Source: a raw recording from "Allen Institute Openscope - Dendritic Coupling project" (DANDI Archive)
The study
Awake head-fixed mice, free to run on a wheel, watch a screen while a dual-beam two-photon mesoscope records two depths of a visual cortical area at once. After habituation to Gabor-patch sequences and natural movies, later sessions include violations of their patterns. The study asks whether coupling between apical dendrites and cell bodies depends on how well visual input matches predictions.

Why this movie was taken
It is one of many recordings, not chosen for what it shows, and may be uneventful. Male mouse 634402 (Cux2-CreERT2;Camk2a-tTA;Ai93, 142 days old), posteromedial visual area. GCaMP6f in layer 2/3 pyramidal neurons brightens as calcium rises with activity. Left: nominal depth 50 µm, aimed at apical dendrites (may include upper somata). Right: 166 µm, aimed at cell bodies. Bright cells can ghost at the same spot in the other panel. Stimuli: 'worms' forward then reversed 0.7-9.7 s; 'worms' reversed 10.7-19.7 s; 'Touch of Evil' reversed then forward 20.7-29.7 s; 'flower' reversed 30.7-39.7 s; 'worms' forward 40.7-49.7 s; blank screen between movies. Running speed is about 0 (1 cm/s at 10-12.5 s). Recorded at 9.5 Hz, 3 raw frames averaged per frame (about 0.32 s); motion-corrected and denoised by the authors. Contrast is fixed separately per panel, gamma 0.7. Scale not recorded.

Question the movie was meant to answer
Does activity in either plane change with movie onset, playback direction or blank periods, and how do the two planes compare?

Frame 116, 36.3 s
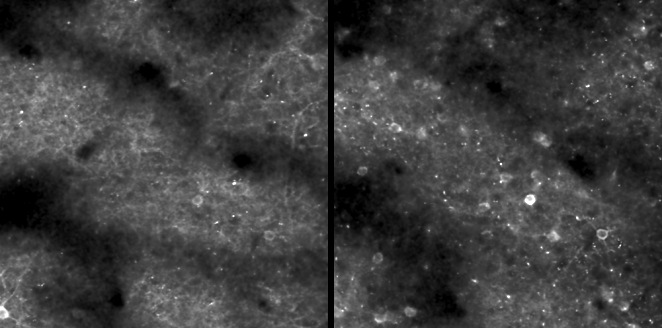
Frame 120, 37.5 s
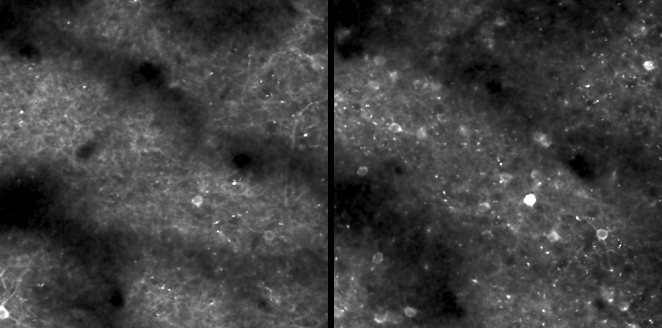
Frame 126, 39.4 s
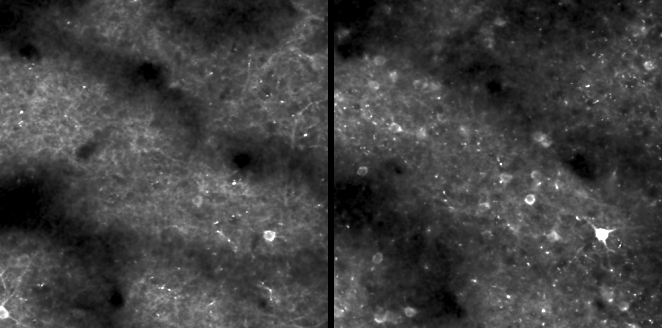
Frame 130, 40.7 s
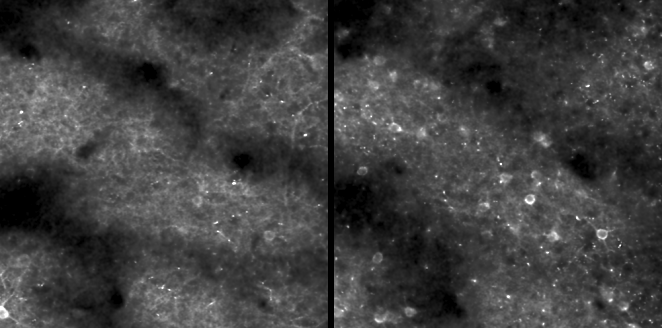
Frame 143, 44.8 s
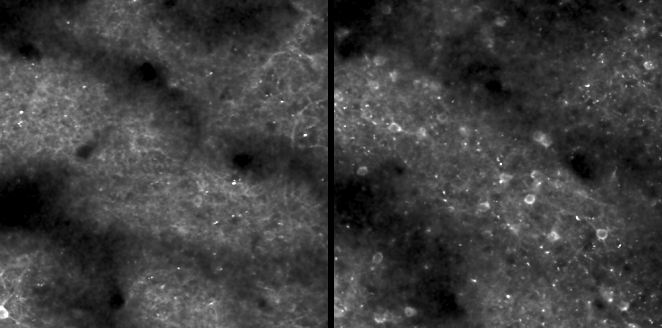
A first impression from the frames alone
Distributed apical event lasting over three seconds with no matching deep signal, in processes several of which flashed together earlier. Scattered shallow processes rise together near 37.2 s, hold a plateau, step higher at 39.4 s, fall together after 39.8 s and are near baseline by about 42.5 s. Most other shallow events last about one second. Several of the same processes also brightened together near 25.6 s, so they look like a recurring co-active set. Inference: this could be one tuft in a prolonged dendritic calcium event, one axonal arbor spiking repeatedly, or several neurons sharing input. It is the strongest candidate for apical activity not explained by an imaged soma. The parent soma may simply lie outside the deep plane, so the event does not show uncoupled dendrites.

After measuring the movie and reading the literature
Eleven scattered fibre pieces brighten together near surface
In one 50-second movie of a mouse's visual cortex, eleven separate pieces of thin fibre near the surface brightened together once for roughly one to three seconds, with no cell body in view following the whole pattern; the same places also brightened together, weakly and during a busy moment, in a recording nine days earlier, and denoising has stretched the event.

Three deciding tests could not be run: raw full-session traces, a z-stack, and a search of all somata. What follows rests on one event in one 50 s excerpt and one episode in an earlier movie of the same mouse.

Near the surface of visual area PM, 11 of 11 thin segments, selected because they rose, brightened together late in the reversed 'flower' movie. All reached half-rise at 36.9-37.9 s, held a shoulder and stepped up near 39.4-39.8 s; 10 of 11 had half-fallen by 41.7 s. Their correlation in this window is 0.70, against at most 0.19 in control sets. Lateral shifts stay under 0.1 px.

The duration needs correcting. In 6 of 6 movies, sharp isolated transients stand on a pedestal that begins before them and ends 10-11 displayed frames away on both sides, at the same frame count in the movie recorded at 11.2 Hz. The denoiser is the likely source (inference). Removing such a kernel lowers the plateau from 0.65 to 0.41-0.56 of peak and shortens the half-maximum span from 3.2 s to 2.5 s or 1.3 s. A two-step event remains, but one long plateau is not shown.

The repeat at 25.6 s is real but weak: 7 of 11 segments exceed controls, while the brightest processes are others without a main-event response. Nine days earlier, during Gabor patches, 10 of 11 segments could be located and rose together around 15-20 s. Nine event-matching components rose more than 107 components active at other times (median 0.020 against 0.000, p=0.0008). Against a strong reading, only 3 of 9 pass r 0.6 and 1 of 9 passes amplitude 0.03, the window came from the same segments, a running bout overlaps, and a star-shaped structure and several deep components follow the same episode. Stable membership is suggested, not established; shared arousal is a live alternative.

No deep component matches the full main-movie pattern. The step coincides with deep somata at 268,234 and 222,186, but the first has a large event near 13 s with no segment above controls, and the second fires only briefly. The parent may be out of plane, as the first reader said, so uncoupling is not shown.

I favour one axonal arbor or a few similarly driven axons (about 40%), over several neurons sharing input (30%) or one tuft (25%). Beading favours axons; private transients in at least three segments argue against one clean compartment. The nearest opened paper, PMC6821494, already reports dendritic activity lasting up to seconds, and PMC6974354 reports widespread correlated tufts. Only this instance is new. No source paper was found.

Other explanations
1. Several neurons sharing visual or state-related input: about 30%. For: deep activity peaks at 39.4 s (541 active pixels, highest of 31.6-43.9 s); the earlier-day episode includes other shallow and deep structures; 25.6 s recruits only partly overlapping processes; private transients. Against: tight shape match across 11 segments, and most of 107 other active components do not join the earlier episode.
2. One tuft of an unseen neuron, by prolonged dendritic calcium or back-propagating bursts: about 25%. For: tight co-timing. Against: thin beaded segments, private transients, no visible trunk.
3. Whole event made by denoising, crosstalk or focus: under 5%. Denoising explains part of the shoulders, but the pedestal is only about 5-20% of a peak, and most segments have no comparably bright deep source. Raw data could not be checked.
4. Tuft of deep soma 268,234: under 5%. Its event near 13 s has little or no segment response: 0 of 11 segments exceed the control 99th percentile at 13.3 s.
5. Tuft of deep soma 208,310: under 5%. It has events near 33.8 and 39.3 s but also at about 7.5, 14 and 27.5 s without the group.

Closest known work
Nearest: PMC6821494 (Kerlin 2019; opened by passages). L2/3 and L5 dendrites in motor cortex; most dendritic transients coincide with global events; sustained branch activity can outlast a global event by hundreds of ms or even several seconds, with an L2/3 example. Same: seconds-long dendritic signals. Differs: traced cells with a soma or trunk reference; ours are unidentified segments in PM.
PMC6974354 (Francioni 2019; opened by passages): L5 tufts in V1, branch r at or above 0.92. Same: scattered co-active branches. Differs: L5, linked to the soma.
PMC7001879 (opened by passages): L2/3 and L5 layer 1 dendrites in barrel cortex, segmented arbors over 100 um. Same: distributed co-active layer 1 segments. Differs: behaviour-linked.
PMC10860604 and PMC10192216 (opened by passages): discontinuous dendritic ROIs in Cux2 mice; the same ROIs are matched across days. Differs: somata and dendrites not in the same neurons.
PMC9233502 (not opened; abstract only): tuft versus basal dendrites of L2/3 neurons.
Left as new: only this instance in PM, with a second co-active episode nine days earlier; not a new kind of event.
The DeepInterpolation paper could not be reached. That it predicts a frame from about 30 on either side is recalled, not read; the record does not name the denoiser.

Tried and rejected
- Lateral motion: sub-pixel and unrelated.
- Parent soma in the deep plane: among the deep components active late in the movie (top 25 by correlation listed), none shows plateau, step and 25.6 s rise at clear amplitude; small correlates may be ghosts or neuropil.
- Soma 268,234 as driver: 0 of 11 segments pass control p99 at 13.3 s, though the step and the 33.8 s bump coincide with it.
- 25.6 s as a full repeat: rejected, 7 of 11 weakly, other processes brighter.
- Star-shaped structure at 154,314 in the earlier movie as common parent: r 0.74 with the segments that day, but main-event amplitude only 0.009 and a different, sharper time course.
- Map overlap between days: 0.122 against a misaligned maximum of 0.080, modest.
- Can processing or excerpting produce it? Averaging three raw frames blurs by about 0.3 s and cannot make the pedestal or an event this long; the panel reduction (496 to 328 px) could merge neighbouring fibres but not link distant segments. Denoising stretches it. The clip is 480 of 37414 raw frames (1.3%), so recurrence and rarity in the session are unknown.

